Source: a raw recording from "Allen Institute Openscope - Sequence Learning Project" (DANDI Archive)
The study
Head-fixed mice passively watch three 2 s greyscale natural movie clips (A, B, C) while two-photon microscopy images four visual cortical areas at two depths each. Random-order sessions precede and follow training on the fixed sequence A-B-C. The study asks whether cortical neurons come to predict a learned sequence.

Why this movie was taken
It is one excerpt of many, not chosen for its content, from a random-order session after three training sessions, 45 min in. Awake male mouse 684475, 109 days old (Cux2-CreERT2;Camk2a-tTA;Ai93), has GCaMP6f in upper-layer excitatory neurons; it brightens when a cell fires. Area AM, 270 µm deep. Left: fluorescence. Right: dF/F against each pixel's clip median, 0% black to +18% white, smoothed more. Flickering speckle is noise. 142 frames over 59.26 s, about 0.42 s apart, each averaging 4 raw frames; 1.21 µm per pixel. Motion-corrected by the authors; no bleaching correction. Running speed 0 throughout. Onsets (s): A 2.8, 6.8, 14.8, 28.8, 40.8, 48.9; B 26.8, 34.8, 46.9, 52.9; C -1.2, 0.8, 4.8, 10.8, 16.8, 36.8, 38.8, 44.9, 50.9, 54.9, 58.9; grey 8.8, 12.8, 18.8-24.8 (four), 30.8, 32.8, 42.9, 56.9.

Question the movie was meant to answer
Does fluorescence in this field change during the clip, where and when, and does any change relate to the clips or grey screen?

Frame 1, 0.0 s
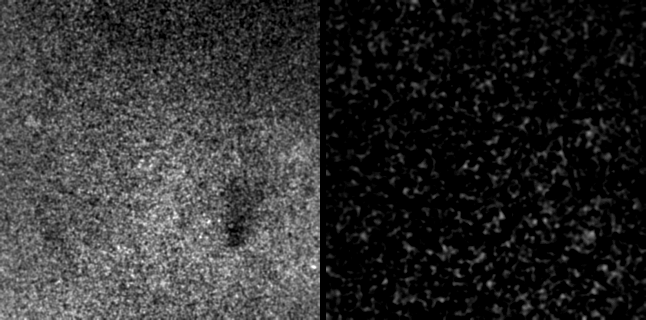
The tissue is area AM, a higher visual area, imaged 270 µm down, where layer 2/3 probably approaches layer 4. The labelled cells are excitatory pyramidal-type neurons, surrounded by neuropil, the mesh of their dendrites and axons. When a neuron spikes, calcium enters through voltage-gated channels and binds GCaMP6f, which brightens within a few hundred milliseconds or less and fades over roughly a second or less, so brief bursts should span only one to a few frames here. Visual drive reaches AM largely from primary visual cortex and the thalamus. The experiment asks whether these neurons respond to the clips, now in random order, and whether training has left any trace of prediction.

At this moment the awake, stationary mouse is 1.2 s into clip C, yet the population shows no clear coordinated response. The raw fluorescence is a diffuse haze with few distinguishable somata, suggesting mostly dim, neuropil-dominated resting signal. A dark elongated gap is probably a blood vessel, which excludes the indicator, and the dimmer tissue along one side may lie beneath a surface vessel. In dF/F, one compact patch rises weakly above the speckle; it could be a slightly active soma or neuropil, but one frame cannot separate it from noise.

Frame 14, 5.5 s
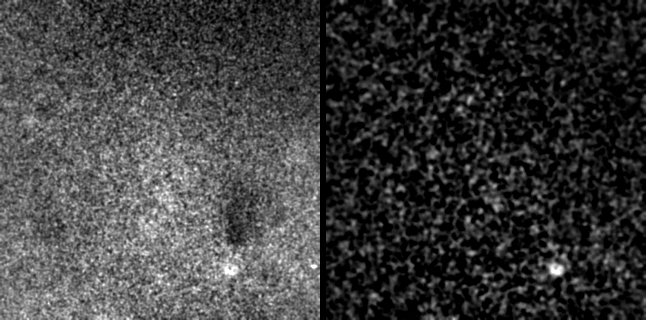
One pyramidal neuron beside the lower end of the presumed vessel has fired, probably a burst of spikes, and much of the surrounding neuropil brightens with it. The cell is quiet at 4.6 s and bright at 5.5 s, 0.7 s into clip C, a rise fast enough for spike-driven calcium entry. Its ring shape marks it as a soma: GCaMP6f fills the cytoplasm and is largely kept out of the nucleus.

A different soma, across the vessel, fired earlier and alone: it starts to brighten at 2.9 s, peaks at 3.4 s, 0.6 s into A, and is gone by 3.8 s, as a short burst would be. The two cells are therefore not driven together.

The haze begins to lift at 5.0 s, 0.2 s into C, and rises across the field by 5.5 s, which may reflect many dendrites and axons active together, through visual input or an arousal shift. The tissue's fixed landmarks stay as they were, so axial brain movement is a weaker explanation.

The lower cell was at most faintly raised at 1.7 s, 0.9 s into the previous C, without such a field-wide lift. A preference for C is therefore only a guess. The weak patch at 0.0 s did not persist and was probably noise.

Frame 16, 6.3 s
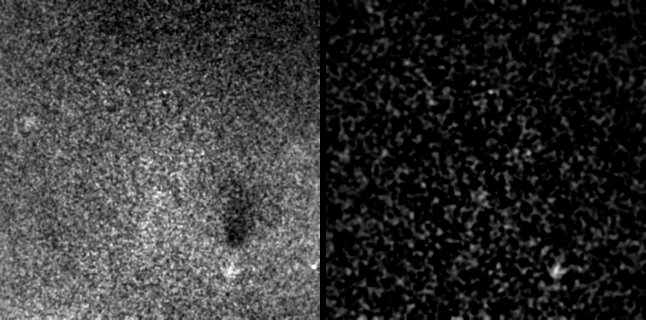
The neuron beneath the presumed vessel has stopped its strong firing and is clearing calcium. Its signal is somewhat weaker at 5.9 s and clearly dimmer and patchier at 6.3 s, though still above the speckle. A peak near 5.5 s with a fade over about 0.8 s fits one burst followed by few or no spikes: membrane pumps and exchangers, with uptake into the endoplasmic reticulum, probably lower calcium while GCaMP6f releases it. The prongs in the fading patch could be proximal dendrites, but noise can shape them too.

The neuropil lift also subsides, and the field is now darker in dF/F. Clip C runs until 6.8 s, so both declines begin while it is still playing. If the clip drove this cell, it responded to a particular moment rather than to the whole clip. Shared timing fits common input or arousal, but slight axial movement remains possible for the haze. No other soma clearly joins in.

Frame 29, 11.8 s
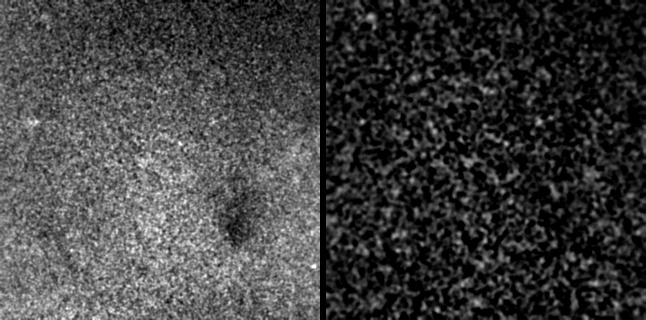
The first neuron finishes clearing its calcium, fading to a trace by 7.1 s and into the speckle by 8.0 s. It stays quiet as clip C returns: at 11.8 s, 1.0 s into C, it is no brighter than its surroundings, although it was clearly bright at the same point of the previous C. That weakens the guess of a C preference, or means the response is unreliable from one showing to the next.

The neuron across the presumed vessel, in the place that flashed at 3.4 s, fires a strong burst. It is absent at 10.1 s, already bright at 10.5 s, off scale at 10.9 s, fading at 11.3 s and gone at 11.8 s. It fires before C begins, 1.7 s into grey, so this clip cannot have started it, and its return to the same place rules against a drifting particle.

The neuropil is dim during A and lifts modestly by 10.1 s, still in grey, which fluctuating arousal could explain. It then lifts much further between 10.9 and 11.8 s, 0.1 to 1.0 s into C, at the same phase as the rise at 5.5 s. That second step could be weak visual drive to many processes, added to a spontaneous rise.

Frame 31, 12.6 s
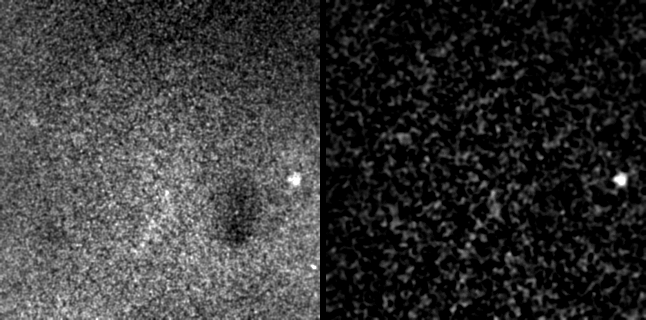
The neuron across the presumed vessel fires a second strong burst within about two seconds. The soma that was bright at 10.5 to 11.3 s is indistinguishable from its surroundings at 11.8 s, off scale in dF/F by 12.2 s and still off scale at 12.6 s, when raw fluorescence shows it slightly brighter. Clearance in between followed by such a rise means renewed calcium entry; the persistence suggests further spikes or a large load still clearing, and dF/F saturation hides any early decay.

The rise begins 1.0 to 1.4 s into clip C, so a late scene could have driven it, but the same cell was silent at 6.3 s, 1.5 s into the previous C, and had just burst from grey and earlier in A. A cell that fires in all three conditions is more likely following recurrent or other internal input than a particular image.

Meanwhile the neuropil dims while clip C is still playing, so this cell is not following a field-wide increase. The haze fell in the same way late in the previous C, which suits a brief response to the start of the clip rather than sustained drive.

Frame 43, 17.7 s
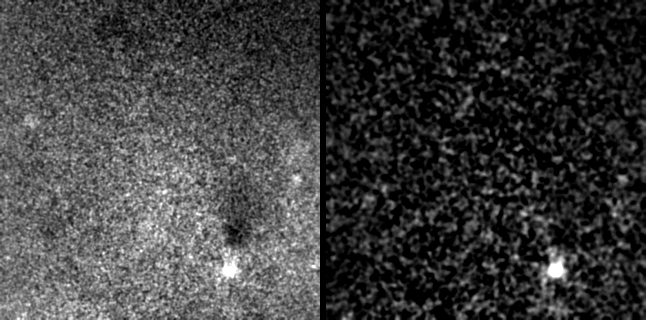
The pyramidal neuron at the lower end of the presumed vessel, the one that fired at 5.5 s, has fired strongly again. It is quiet at 16.8 s, as clip C starts, rising at 17.2 s and off scale at 17.7 s, 0.9 s into C, close to its earlier timing. It is not exclusive to C: it also brightens for one frame at 15.6 s, 0.8 s into clip A, and more faintly at 13.4 s, in grey. A C preference, if any, is loose.

The neuron across the vessel fades by 13.4 s, so slow clearance did not prolong its last event. It is off scale again by 13.9 s, 1.1 s into grey, stays so through 15.1 s and falls to near baseline by 16.4 s. Staying bright for over a second means continued spiking, and its start in grey fits spontaneous or internally driven firing. At 15.6 s its decline overlaps the other cell's flash, so the two do not rise together.

The neuropil lifts again at 17.7 s, at the same phase of C as at 5.5 and 11.8 s. A brief response to the opening of C, shared by many dendrites and axons, is becoming more likely, though arousal remains possible.

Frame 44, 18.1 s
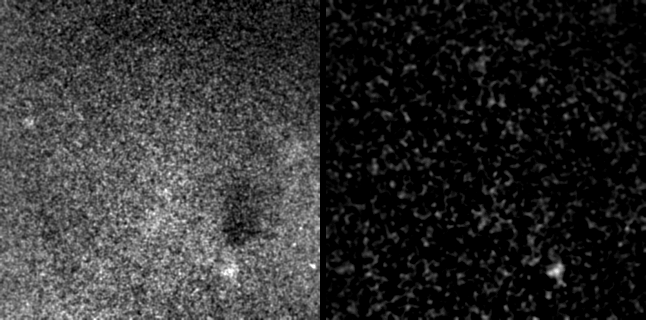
The neuron at the lower end of the presumed vessel has probably stopped its strong firing and is clearing calcium. Its soma drops from off scale at 17.7 s to clearly dimmer and patchier at 18.1 s, 1.3 s into clip C, and raw fluorescence dims too. GCaMP6f can fade this much in 0.4 s after a short burst. The drop looks sharper than after 5.5 s, which could mean fewer trailing spikes, although dF/F saturation hides the true peak.

The clip still has 0.7 s to run, so, as before, any visual drive would have to come from a particular moment in C.

The neuropil falls in the same step, repeating the pairing seen at 5.5-6.3 s. Shared input or arousal fits; the vessel and fixed bright spots do not change measurably, so a focal shift is a weaker explanation for both. Focus also cannot easily explain the cell's brightening, because it stayed quiet when the haze rose at 11.8 s. No other soma clearly joins in.

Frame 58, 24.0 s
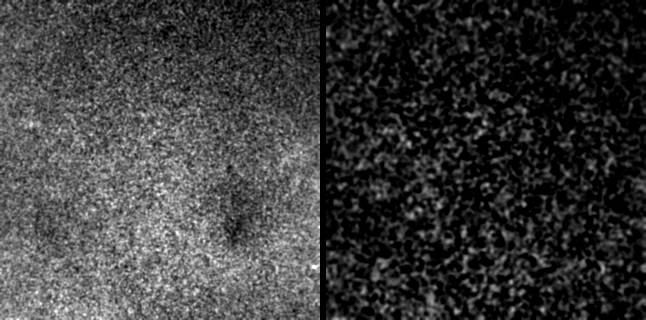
The pyramidal neuron below the presumed vessel bursts again, this time during grey, which argues against clip C being required to drive it. It has cleared much of its calcium by 18.9 s, begins to brighten again at 19.3 s, 0.5 s into grey, climbs to a peak at 19.8-20.2 s, then falls to a weak patch by 21.0 s and into the speckle by 21.9 s. A climb lasting several frames means firing spread over most of a second. Spontaneous activity is likely, though a response to C's disappearance remains possible.

The soma across the vessel, the one active at 3.4, 10.9, 12.2 and 14.3 s, peaks at 20.6 s, is weaker at 21.0 s and no longer stands out by 21.9 s. Its peak follows its neighbour's by about half a second, so the two overlap without being simply synchronous.

The neuropil is dim at 20.2 s, when the first cell is strongest, but lifted at 21.0 and 24.0 s, when that cell is weak or silent. This breaks the earlier pairing, so neither shared arousal nor focus alone explains the cell's bursts. The haze climbs from a trough at 22.3 s to a clear lift at 24.0 s with no clip to drive it, so some lifts are internally generated.

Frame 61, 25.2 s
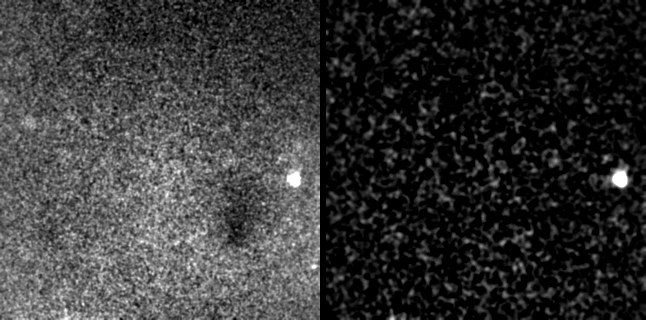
The pyramidal neuron across the presumed vessel, the one active at 12.2, 14.3 and 20.6 s, fires a strong burst with only an unchanging grey screen to drive it. Its soma is indistinguishable at 24.4 s, then off scale in dF/F and the brightest object in raw fluorescence by 24.8 s, about 6 s after the last clip ended. It remains as bright in raw fluorescence at 25.2 s, suggesting continued spiking or a large calcium load still clearing. A short extension toward the vessel at 24.8 s may be a proximal dendrite. With no recent image to explain it, recurrent or other internally generated activity is the likely source, and learned prediction cannot be inferred from one event.

The neuropil's lift in grey culminates at 24.4 s, as high as its strongest lift during C, and it dims by 25.2 s. The soma lights up only as the haze starts to fall, so the population's processes may be active before this cell joins in, but the two do not rise together. A neuropil this active under an unchanging screen points to internal state, such as arousal, as one source of these lifts. No other soma clearly joins in.

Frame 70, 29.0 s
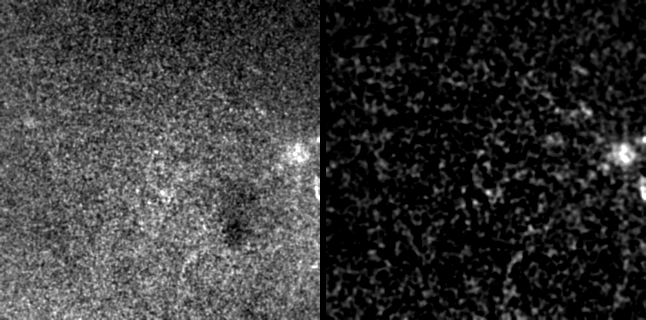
Pyramidal activity shifts between cells across the presumed vessel. The neuron that burst in grey dims by 26.1 s, then returns off scale by 26.5 s, 0.3 s before clip B begins. This indicates renewed firing rather than slow clearance, again without an image to drive it. It fades from 26.9 s and is gone by 27.7 s, when a different, smaller-looking soma about 50 µm away brightens. This second neuron stays bright at 28.2 s, 1.4 s into B, and has faded by 28.6 s. It was silent through all the earlier A, C and grey periods and fires at the first showing of B, so a B scene may have driven it, though one event cannot show that.

At 29.0 s, a broader patch brightens between those two positions, where raw fluorescence already showed a faint glow. Two patches at the tissue's imaged edge strengthen with it; they were faintly present at 28.6 s, before A began, so A did not start this. A curved thread, possibly a neurite, also emerges beyond the vessel's lower end. The vessel and the fixed bright spots elsewhere stay as they were, which favours brief joint firing of several cells and their processes over a focal shift of the whole plane, though a small shift is not excluded.

The neuron below the vessel stays quiet through B.

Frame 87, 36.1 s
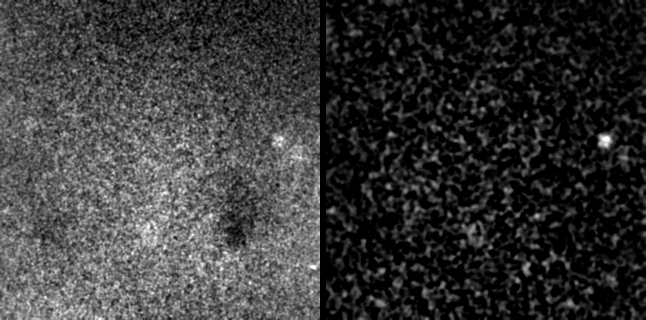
Pyramidal neurons across the presumed vessel fire in turn, the first with only grey on the screen. It brightens by 31.9 s, 1.1 s into grey, peaks at 32.8 s and is gone by 33.6 s, so it fires for about a second before clearing. The second soma is silent at 34.9 s, faint at 35.3 s, and bright at 35.7 and 36.1 s, 0.9 and 1.3 s into clip B. It is the same cell that fired 0.9 s into the previous B, and it has fired at no other time, so a B scene is now a likely cause. Spontaneous firing would have to coincide with the same phase of B twice.

A soma-sized patch at the margin of the field, far from the vessel, also brightens at 33.6-34.0 s in grey and fades by 34.5 s, probably another cell partly in view. On the vessel's near side, a weak ring-shaped patch at 36.1 s barely exceeds the noise.

The structures that appeared together at 29.0 s fade in steps at 29.4 and 29.8 s and are lost by 30.3 s. That decline over about a second matches calcium clearance and supports joint firing. A pinpoint at 31.5 s is too small for a soma; it may be a neurite or a particle.

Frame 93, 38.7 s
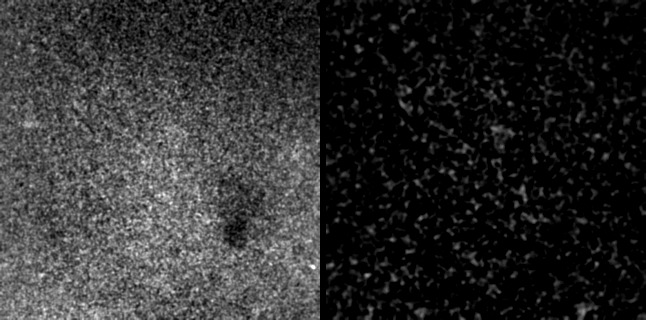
The AM population falls nearly silent through almost the whole of clip C (36.8-38.8 s), with no pyramidal neuron showing a strong burst. The soma across the presumed vessel that was bright at 36.1 s has fallen to a trace by 36.6 s, while B is still playing, and is in the speckle as C runs. A brief burst followed by fast calcium clearance accounts for this; if B drove the cell, it answered one passage rather than the whole clip. The weak ring-shaped patch on the other side fades too, so it gives no firm sign of firing.

The neuron below the vessel fires no strong burst during C. With its earlier silence at 11.8 s and its activity in A and grey, this further weakens its proposed C preference. A faint patch bordering the vessel appears only at 38.2 s and barely exceeds the noise, so it cannot be called a response.

The neuropil dims at 36.6 s, lifts to a small peak at 37.4 s, 0.6 s into C, and is dim again by 38.7 s with C still on. The peak falls at the same phase as the lifts at 5.5, 11.8 and 17.7 s, so a brief response to the start of C is plausible even when no imaged soma joins in; sustained drive is not.

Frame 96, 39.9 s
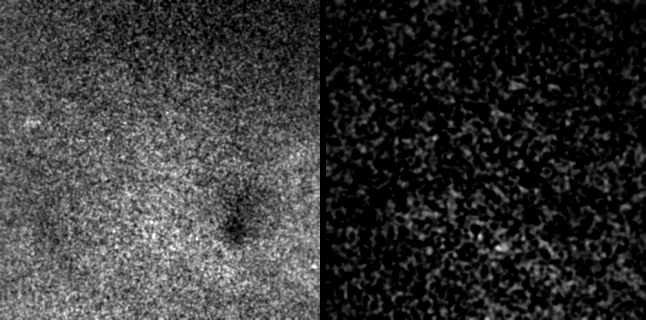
The AM neuropil brightens modestly as clip C immediately repeats, but no pyramidal neuron shows a convincing somatic burst. The haze is dim at 38.7 s, slightly higher by 39.1 s, 0.3 s into the new C, and most raised in the tissue around and below the presumed vessel's level by 39.9 s. Visually driven axons and dendrites could contribute, but similar lifts occurred in grey, so arousal fluctuation or slight axial movement is as plausible.

The neuron at the vessel's lower end stays quiet 0.7 and 1.1 s into C, close to the timing of its bursts at 5.5 and 17.7 s. Adaptation to the repeat cannot easily explain this, since it was also silent in the preceding C.

A pinpoint at 39.5 s is too small for a soma and is gone by 39.9 s, so it may be a neurite, particle or noise. A small patch then appears elsewhere, toward the field's centre from the vessel; it could be a weakly active cell, but one frame cannot show that.

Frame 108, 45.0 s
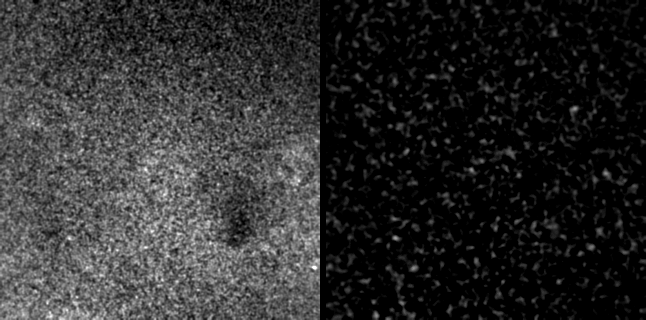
The pyramidal neuron at the presumed vessel's lower end fires again, more weakly than in its earlier bursts, late in clip C. Its soma is quiet at 39.9 s, brightest at 40.3 s, 1.5 s into C, still visible at 40.8 s as A begins, and only a trace by 41.6 s, consistent with a short burst followed by calcium clearance. The burst precedes A, so a late scene in C or internal activity drove it. It comes 1.5 s after C onset, against 0.7-0.9 s for the earlier bursts during C, so it does not restore the proposed timing preference.

The neuropil dims as this cell brightens, again separating its firing from a field-wide rise. A brings only a modest lift, around 41.6-42.0 s. During grey, a short streak at 43.3 s, probably a neurite, is gone by 44.1 s. A small ring-like patch then appears nearby, barely above speckle. By 45.0 s the haze has fallen and no soma is clearly active; at 0.1 s, the new C is too recent to judge.

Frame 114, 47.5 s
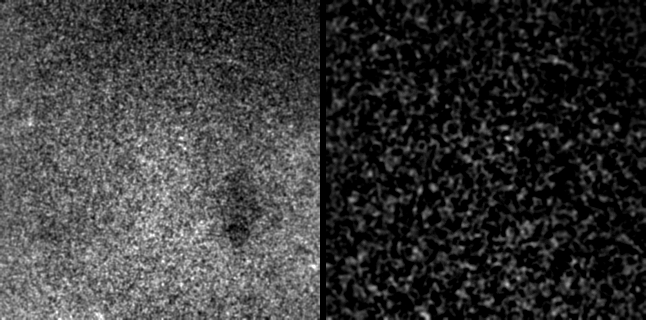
The AM neuropil brightens soon after clip C begins and fades before it ends, while no pyramidal soma shows a convincing burst. The haze is low at 45.0 s, raised at 45.4 and 45.8 s (0.5 and 0.9 s into C), and lower by 46.2 s. Similar lifts occurred roughly 0.6 to 1.1 s into C at 5.5, 11.8, 17.7, 37.4 and 39.9 s, so weak visual drive to many dendrites and axons now looks more plausible than earlier notes allowed. It remains unproven: no lift was noted at that phase near 1.7 s, and the haze also rose in grey.

The neuron at the vessel's lower end stays quiet, so any such drive does not reliably make it burst.

The haze rises again at 47.5 s, 0.6 s into B, so the lift is not exclusive to C. A thin, curved thread, probably a neurite, emerges away from the vessel in both signals; it could be active, or brought into focus by slight axial movement.

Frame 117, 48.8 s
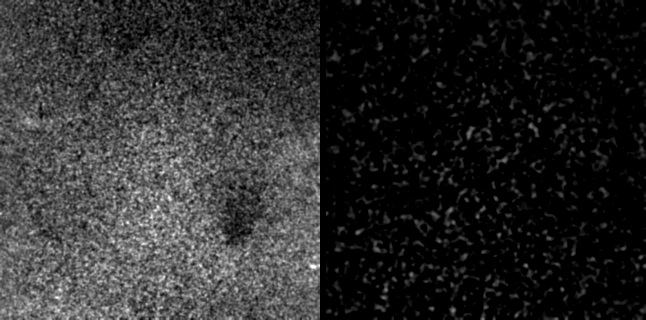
The B-responsive neuron across the presumed vessel brightens again, weakly, in the third showing of B. Its soma rises above its surroundings at 47.9 s, 1.0 s into B, is fading at 48.3 s and is gone by 48.8 s. The signal is about half that at 27.7 and 36.1 s, so the cell probably fired fewer spikes, but the place and the phase are the same. Three responses to three showings, and none to A, C or grey, make a particular B scene the likely cause. Its varying size shows that the response is reliable in timing rather than strength.

The AM neuropil lets its early-B lift subside before the clip ends. The haze is still raised at 47.9 s, then falls at 48.3 s and further by 48.8 s, just before A begins. This resembles the rise and fall during C at 45.4-46.2 s, so a brief, shared response to early clip content remains possible, with many weakly active dendrites and axons losing calcium as input wanes.

The thread seen at 47.5 s no longer stands out by 47.9 s, which fits either a brief neurite signal or loss of focus. The neuron below the vessel stays quiet.

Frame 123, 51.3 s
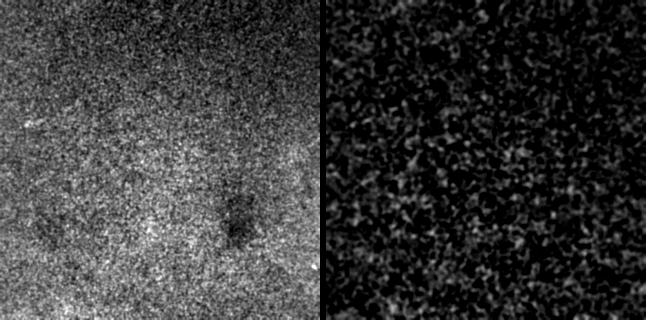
The AM neuropil brightens again as clip C begins, without a convincing somatic burst. The haze stays low late in A, is only slightly higher at 50.9 s, and lifts across most of the field by 51.3 s, 0.4 s into C. This adds to the early-C rises and fits weak visual drive spread over many dendrites and axons. It is slightly earlier than most of them, but the vessel and fixed bright spots give no sign that the plane moved.

A brings only a brief, weaker lift at 49.2 s, 0.3 s after onset, gone by 49.6 s. A compact spot across the vessel stands out with it in both signals, in the place of the neuron that burst repeatedly in grey, then fades. At about twice the noise it could be a few spikes in that cell, which has been quiet since about 33 s. Its neighbour, which responded in each B, is silent in A, as it was in every earlier A.

The neuron below the vessel stays quiet through A; C is too recent to judge its 0.7-0.9 s window.

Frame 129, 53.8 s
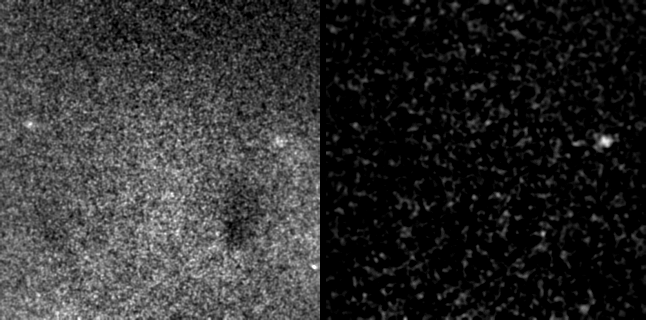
The B-responsive neuron across the presumed vessel fires a short burst in the fourth showing of B. Its soma is absent at 53.4 s and bright in both signals by 53.8 s, 0.9 s into B, beside a patch of steady faint glow. The rise within one frame fits spike-driven calcium entry. It is the same cell that brightened 0.9 to 1.0 s into B at 27.7, 35.7 and 47.9 s, and it has stayed silent through every A, C and grey period. Spontaneous firing is now a poor explanation; a scene somewhat before 0.9 s into B probably drives it, allowing for the time signals take to reach AM and GCaMP6f to brighten.

The neuropil's early-C lift wanes by 52.1 s, 1.2 s into C, repeating the earlier rise and fall. A slighter lift at 53.4 s, 0.5 s into B, is lost as the soma brightens, so the soma does not follow the haze, and its selectivity is not borrowed from the surrounding neuropil.

The neuron below the vessel stays quiet 0.8 s into C, further weakening its proposed C preference.

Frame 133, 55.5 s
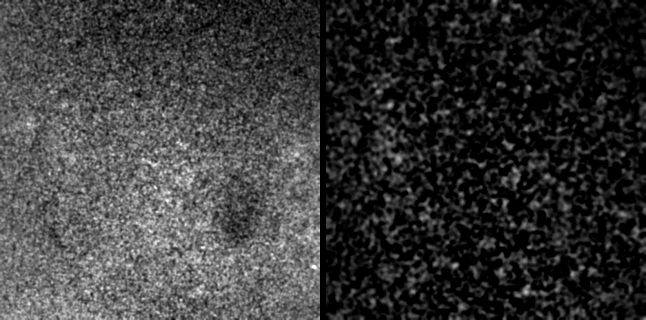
The B-responsive neuron across the presumed vessel clears its calcium while B is still playing, and the AM neuropil then brightens as C begins. The soma is weaker by 54.2 s and lost in the speckle by 54.6 s, so its signal lasted under about a second, fitting a short burst with little further spiking. It fell at the same late phase of B at 28.6 and 36.6 s, so it answers one passage of the clip rather than its whole length.

The haze stays low through late B, rises slightly at 55.1 s (0.2 s into C, early for visual drive) and clearly at 55.5 s (0.6 s in), most strongly in tissue far from the vessel. This adds another early-C lift, consistent with weak input spread over many dendrites and axons. The vessel and fixed bright spots show no matching change, so tissue movement does not readily explain it.

No soma clearly joins in, and the neuron below the vessel is still quiet at 0.6 s, just before its earlier burst timing.

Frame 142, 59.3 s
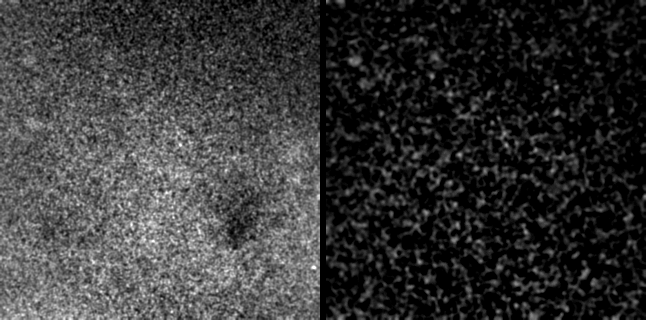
The AM neuropil loses its early-C lift, then brightens again as the next C begins, with no convincing somatic burst. The haze is low by 56.3 s, 1.4 s into C, dim through most of the grey, and raised across much of the field at 59.3 s, 0.4 s into C. The slight lift at 57.2 s comes 0.3 s into grey and is small. Weak visual drive to many dendrites and axons explains the early-C rises better than axial movement, which the fixed landmarks do not show.

A compact spot far from the vessel appears at 57.2 s in both signals and lingers at 57.6 s, and a short streak lies there at 58.0 s. The same site glowed at 13.0-13.4 s, also just after C gave way to grey, so it is probably one active neurite or small cell, perhaps sensitive to a clip ending. The neuron below the vessel shows no residual calcium at 56.3 s.

Over the clip, most somatic firing was sparse and tied to no image, often in grey. Two links to the clips stand out: one neuron across the vessel fired at the same phase of all four B showings and at no other time, and the haze rose early in every complete C. Neither is evidence of sequence prediction.

